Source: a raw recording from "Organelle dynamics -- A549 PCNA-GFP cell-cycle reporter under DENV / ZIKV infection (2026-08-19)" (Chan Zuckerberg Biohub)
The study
Live A549 human lung adenocarcinoma cells, endogenously tagged with PCNA-GFP, were left uninfected (well B2) or infected with dengue (B3) or Zika virus (B4) at MOI 5, 70,000 cells seeded per well, and imaged in 3D on a combined label-free and light-sheet microscope. There are 25 fields per condition, one well each; fields of one well can overlap, so they are not independent replicates.

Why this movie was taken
It is one Zika-well field in a collection comparing cells across the three conditions; it was not chosen for what it shows. Left panel: PCNA-GFP (white), which marks DNA replication foci and serves as an S-phase reporter. Right panel: label-free phase of the same field, one plane. No channel reports which cells are infected. 67 frames, 30 min apart, from 5 h to 38 h after infection; 0.227 µm per pixel. Fluorescence is a projection that may not span the cells' whole depth, shown at gamma 0.55 with fixed contrast; the brightest parts can saturate. Bleaching, drift and focus are uncorrected.

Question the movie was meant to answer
How, if at all, do the PCNA signal, cell-cycle behaviour and appearance of cells in a Zika-infected well change over this period?

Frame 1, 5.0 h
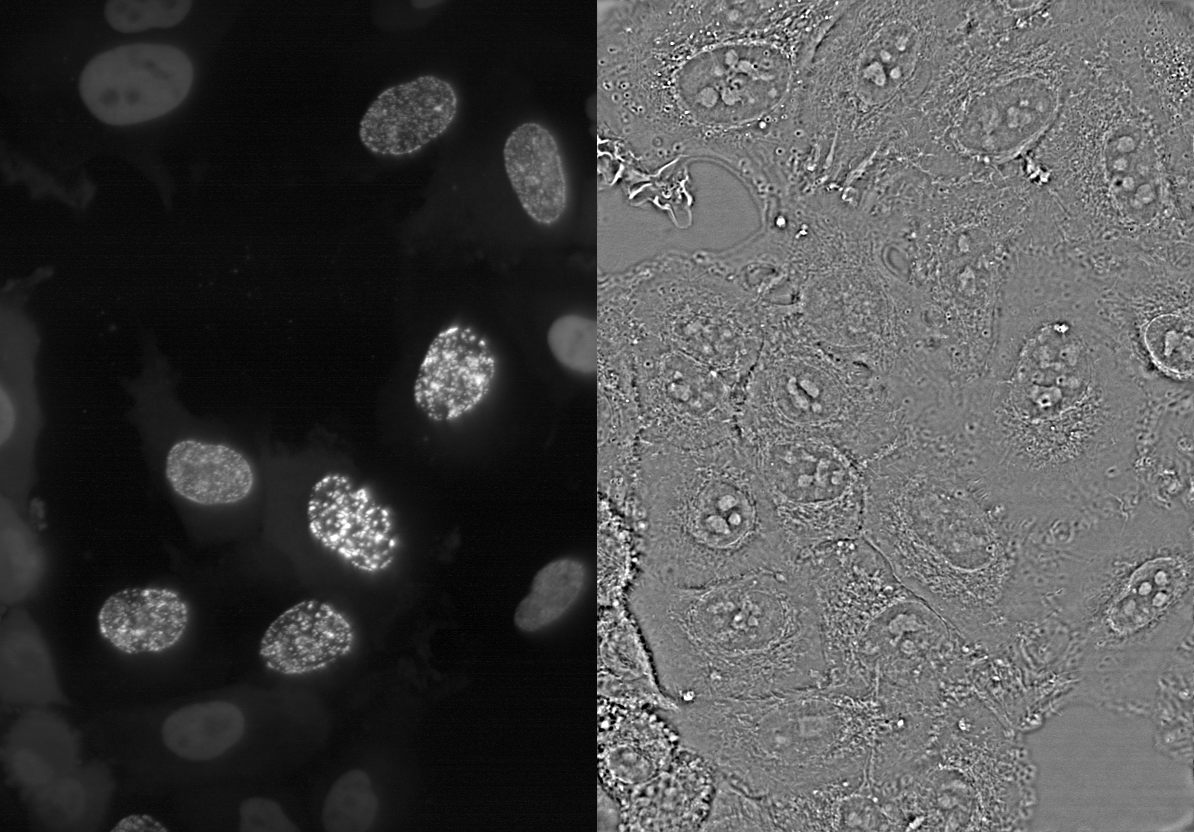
These A549 cells form a spread, nearly confluent epithelial sheet and are dividing out of step with one another, with many copying their DNA at 5 h. PCNA is the ring-shaped clamp that tethers DNA polymerases to the template. It is diffuse in the nucleus in G1 and G2 and gathers at replication sites in S phase, so its pattern reports cell-cycle position.

About eight nuclei carry PCNA foci. Some have fine, dense speckles, which suggests early S phase. Several central nuclei have brighter, coarser foci, which probably means mid-to-late S, when heterochromatin is usually copied. The remaining nuclei hold smooth, dimmer PCNA, some with dark nucleolar gaps, and could be in G1 or G2; one frame cannot separate these. No cell is clearly in mitosis.

The label-free view shows intact nuclei with prominent nucleoli, granular organelles packed around them and thin, flat margins bordering a few cell-free gaps.

Zika is an RNA virus that replicates on remodelled ER membranes in the cytoplasm, and in other cell types it can disturb the cell cycle and cause vacuolation or death. The movie asks whether S phase, division and cell form change here. Nothing yet looks distinctly viral, and the infected cells cannot be identified.

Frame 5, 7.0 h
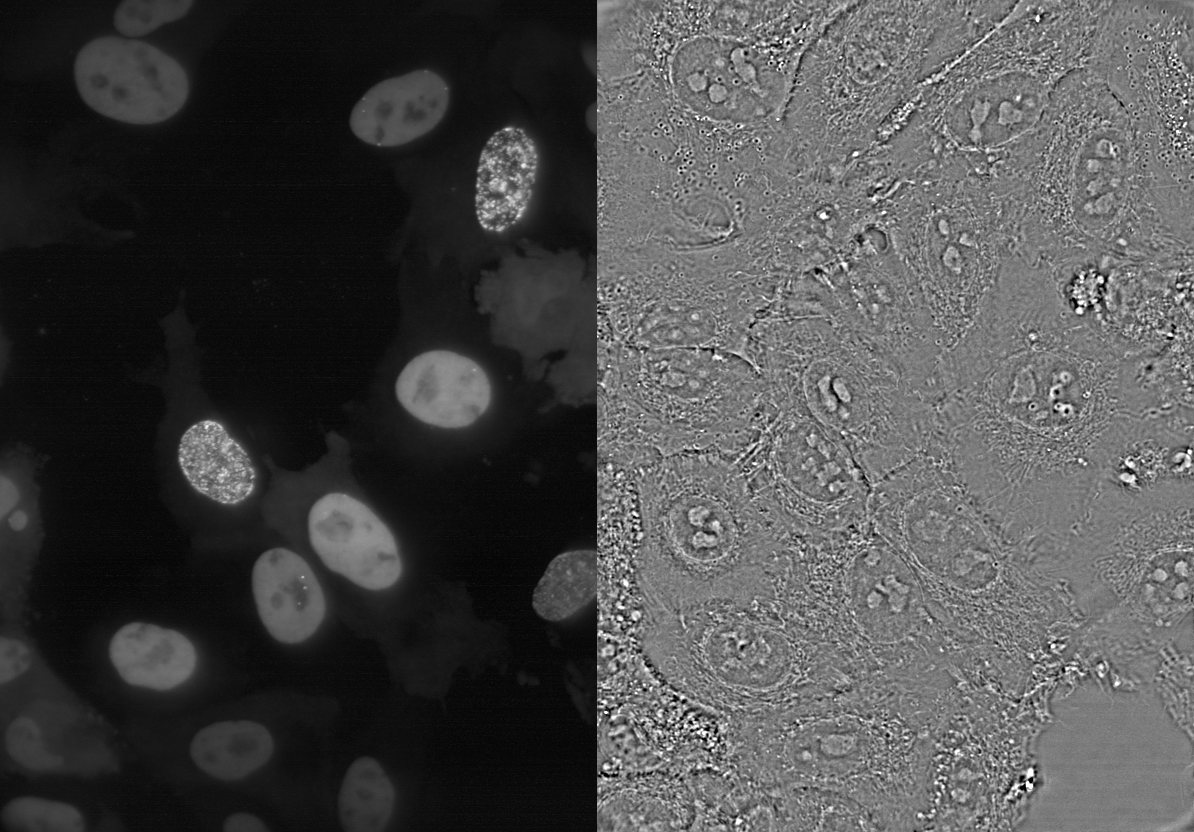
Five cells finish copying their DNA in this interval and pass from S phase into G2. In each, PCNA collects into coarser, often fewer and brighter foci, then spreads evenly through the nucleus between one frame and the next. Completion is staggered: one central cell by 5.5 h, another by 6 h, two lower neighbours by 6.5 h and an upper cell by 7 h. The bright, smooth nuclei that result show that the clamp has been released from chromatin rather than lost. The tiny spots that linger for a while are probably last replication or repair sites.

Two cells are still in S phase, with brighter foci than before. The nucleus at the right edge has gained fine speckles, so it was probably in G1 and is now entering S.

Above it, a cell at the right edge passes through mitosis. Its smooth nucleus loses its boundary by 5.5 h, the cell rounds by 6 h and blebs by 6.5 h, and by 7 h it has flattened and a faint PCNA-holding nucleus is re-forming. That return favours mitotic exit over death. S-phase progression and division look orderly, with no visible viral block.

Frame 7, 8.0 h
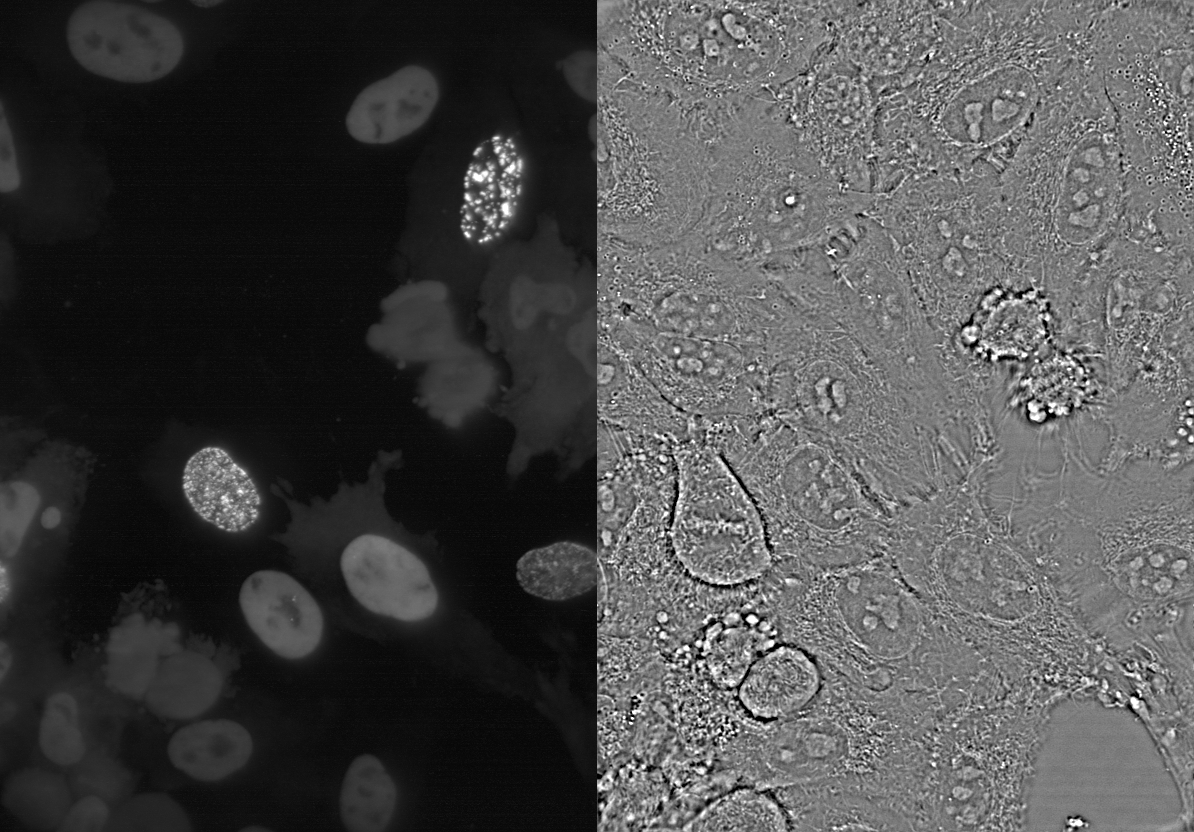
The cells that had finished replication are now entering mitosis and completing it quickly. Two bright, smooth nuclei, one central and one lower left, lose their boundary by 7.5 h. Their PCNA spreads through the whole cell and dims, as expected when the nuclear envelope breaks down and the clamp is diluted rather than destroyed. By 8 h each has become a pair of daughters, several still blebbing; in other cells this reflects cortical contractility at mitotic exit. This supports the earlier G2 reading.

The right-edge cell that left mitosis has flattened further and holds a faint nucleus with nucleoli.

On the left, a cell without visible PCNA-GFP has a metaphase plate at 8 h, and another at the top is rounded at 7.5 h, probably in mitosis too, so the reporter misses some cycling cells.

The upper-right S-phase nucleus now has fewer, larger and brighter foci, consistent with late S, while the right-edge nucleus continues replicating. No mitotic block or clear viral damage is visible.

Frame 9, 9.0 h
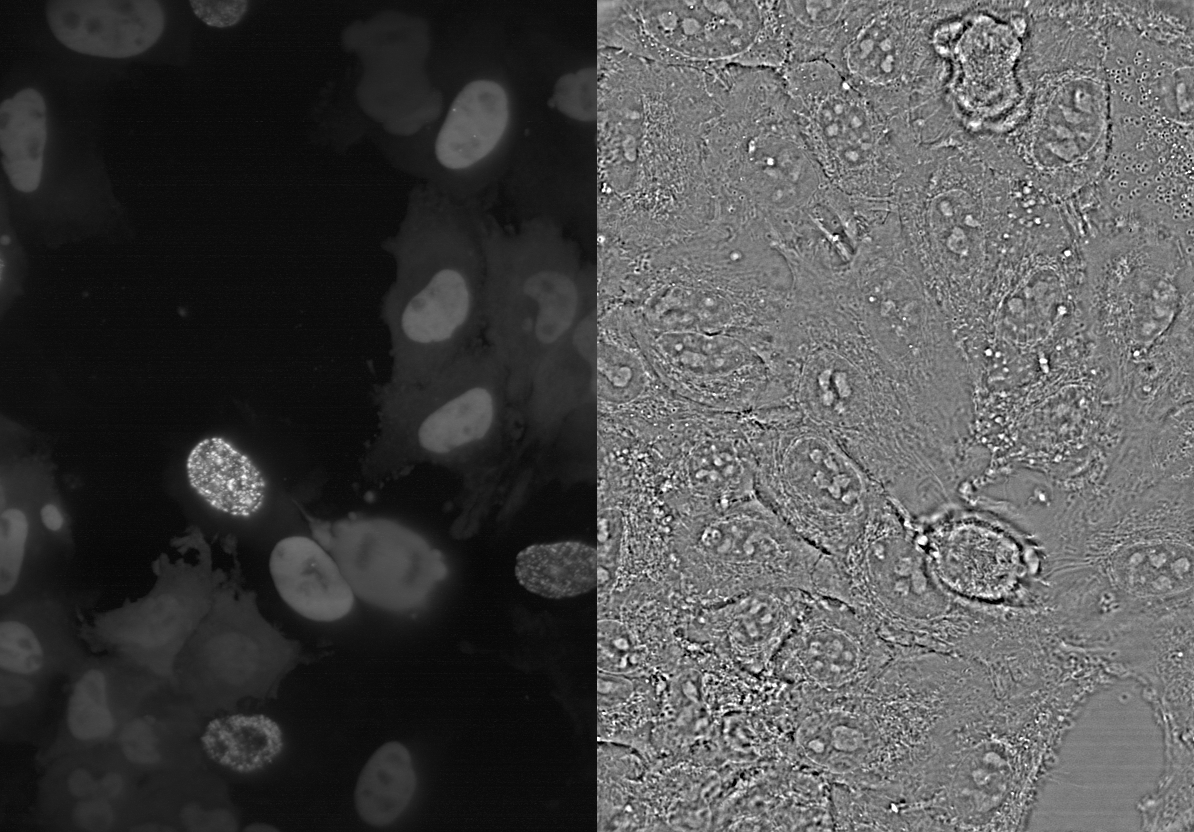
The cells keep cycling through every phase, and this interval catches several transitions at once. The upper-right nucleus finishes replicating: its large late-S foci are gone by 8.5 h, leaving smooth PCNA with a few specks, so it has entered G2. A smooth nucleus near the bottom does the reverse, gaining foci at 8.5 h and keeping them, which shows that it was in G1 and has entered S phase.

Two further cells divide. The central one rounds up, and by 9 h its PCNA fills the cell around darker patches, probably condensed chromosomes that exclude it. The top one is now blebbing and waisted, probably in late anaphase or cytokinesis.

The earlier central daughters have stopped blebbing, flattened and rebuilt their nuclei. PCNA is concentrated in these nuclei by 8.5 h and brightens further, consistent with re-import through new nuclear envelopes. The PCNA-negative metaphase cell appears to have left two interphase daughters.

No viral arrest or damage is evident, though infected cells remain unidentified.

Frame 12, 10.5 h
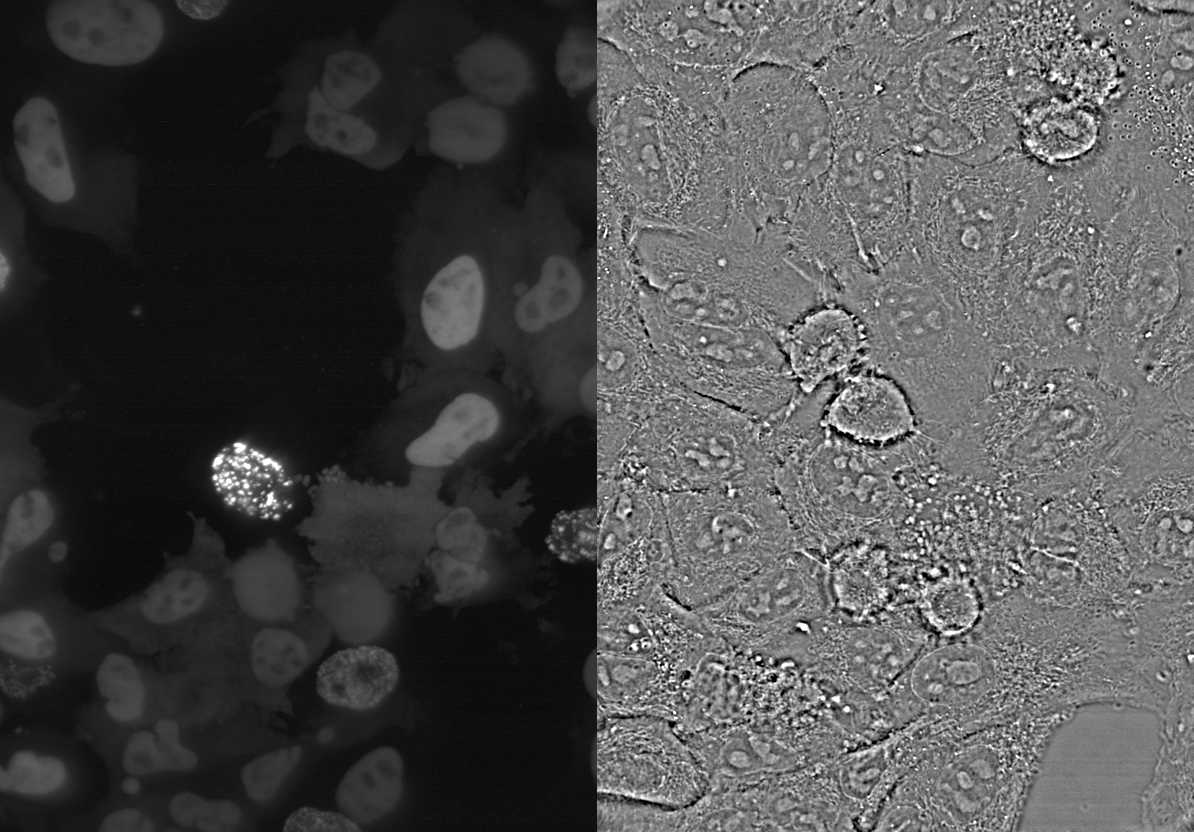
Mitosis continues in several neighbours, so the wave of cells leaving G2 is still moving through. The upper-right cell, whose late-S foci vanished at 8.5 h, has lost its nuclear boundary by 10 h and is two rounded daughters by 10.5 h, implying a G2 of under two hours. The bright, smooth central nucleus follows the same timing. A PCNA-negative cell in the middle also leaves a rounded pair.

The central cell's two dark patches at 9 h were probably separated anaphase chromosomes, but it cleaves abnormally. By 9.5 h it has split into a flattening sheet and a round lobe, and by 10 h both new nuclei form on the lobe's side. A line, probably a cell boundary, lies between them by 10.5 h. The sheet keeps evenly spread PCNA and shows no nucleus, so the furrow probably missed the space between the chromosomes and pinched off cytoplasm alone. The top cell's new nuclei also lie pressed together and could be binucleate.

The brightest S-phase nucleus concentrates PCNA into fewer, larger foci, and the right-edge nucleus coarsens too, consistent with advancing S phase. Cycling shows no clear viral block.

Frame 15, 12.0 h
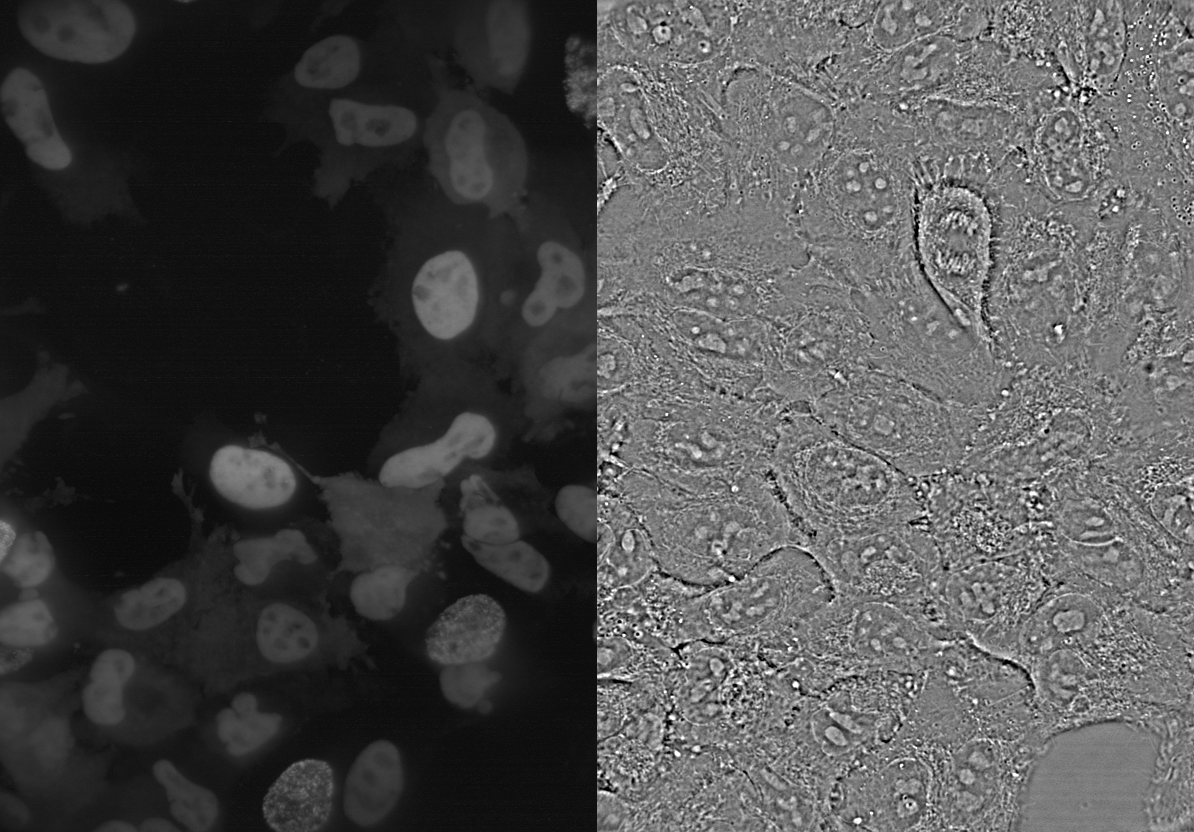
Two more cells finish copying their DNA. The brightest central nucleus drops its late-S foci between 10.5 and 11 h, leaving smooth PCNA and a few specks that fade by 12 h. The right-edge nucleus follows by 11.5 h. It is the nucleus that gained speckles near 7 h, so its clear foci lasted only about 4.5 to 5 h, and it may have begun replicating earlier than I judged. Two lower nuclei keep fine foci and remain in S.

Both PCNA-positive pairs have left mitosis: the rounded daughters flatten and rebuild PCNA-containing nuclei by 11.5 h, some lobed, as young G1 nuclei often are. The top cell's two nuclei have moved apart, weakening the binucleate reading. The central cell's two stay side by side with a line between them, as two daughters would. The sheet left by that division stays spread and granular, still with even PCNA and no nucleus, as a cytoplasm-only fragment would.

A PCNA-negative cell, not visibly rounded at 11.5 h, is in anaphase at 12 h, with two chromosome plates separated and retraction fibres holding its margin. Chromosome segregation therefore continues here, with no evident viral arrest.

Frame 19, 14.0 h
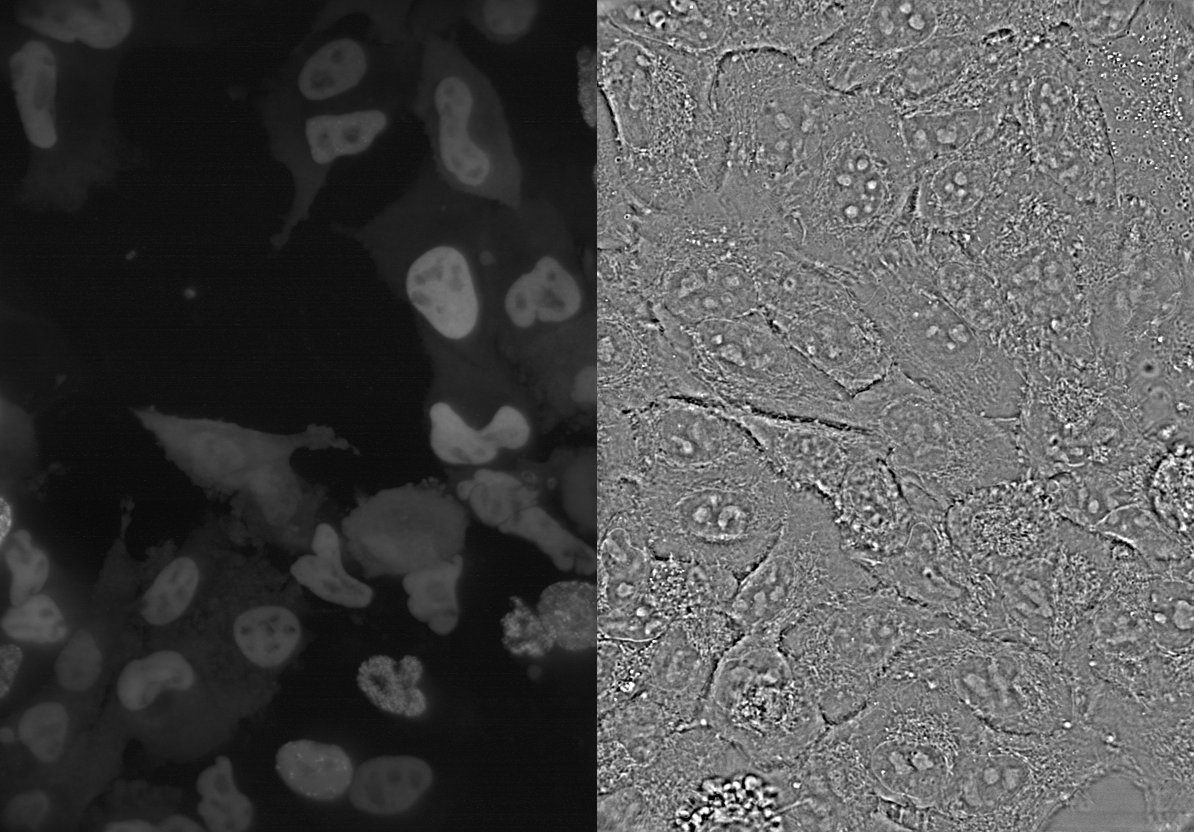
The cells keep replicating and dividing. The central cell that lost its late-S foci by 11 h rounds at 12.5 h with a dark band across diffuse PCNA, probably the metaphase plate. By 13 h it has split into two blebbing daughters, which then flatten and begin rebuilding nuclei. Its G2 lasted about 1.5 h, and mitosis was quick, with no sign of a hold.

Two lobed or oval, previously smooth nuclei nearby gain dense foci, one at 12.5 h and the other at 13.5 h, and keep them. They were probably in G1 and have loaded PCNA to begin S, although the coarse, clumped pattern leaves replication stress or repair possible. A lower nucleus coarsens its foci and releases them by 14 h, entering G2, while its neighbour is still replicating.

At 14 h a PCNA-positive cell at the right edge has rounded, probably for mitosis. A cell near the bottom is intensely blebbed, which could mean mitotic exit or death. The nucleus-free sheet left by the 9 h division has drawn in to a granular oval, its PCNA still diffuse.

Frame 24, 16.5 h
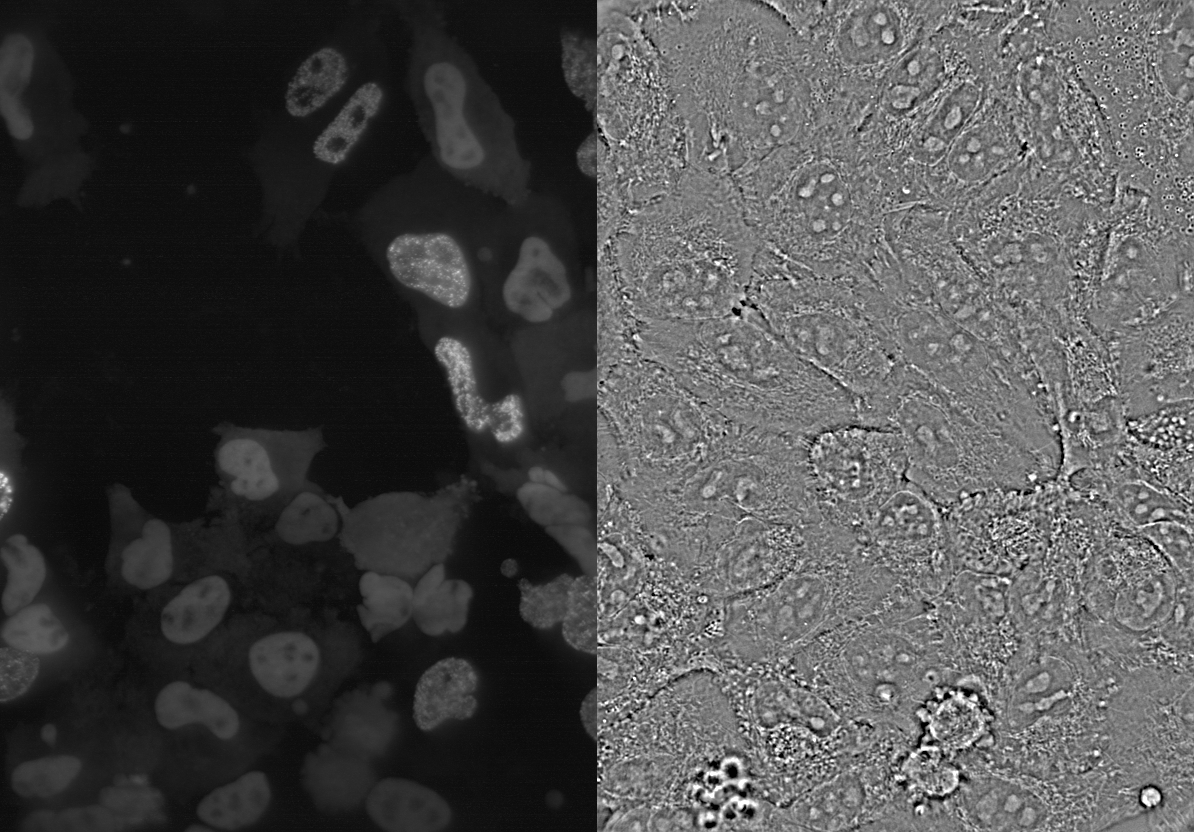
Four more nuclei load PCNA and appear to enter S phase. The top cell's paired nuclei, re-formed after its mitosis near 9 h, gain foci together by 14.5 h, implying a short G1 of about 5 h. This synchrony fits either sister cells or two nuclei sharing one cytoplasm. A U-shaped nucleus fills with bright, coarse foci at 15.5 h and the large nucleus above it follows by 16.5 h. These two are sisters from the central division completed at 8 h, so their G1 lasted about 7.5 and 8.5 h. Direct G1-to-S entry is therefore likely, though PCNA loading at damaged DNA is possible.

The lower cell that released its foci by 14 h loses its nuclear outline at 15.5 h, rounds at 16 h and is two blebbing daughters at 16.5 h. The earlier central daughters have rebuilt PCNA-rich nuclei.

The bottom cell's persistent, swelling blebs now favour death. The granular oval still holds PCNA throughout, as expected of a fragment with no nucleus to gather it; infection cannot be assigned to either.

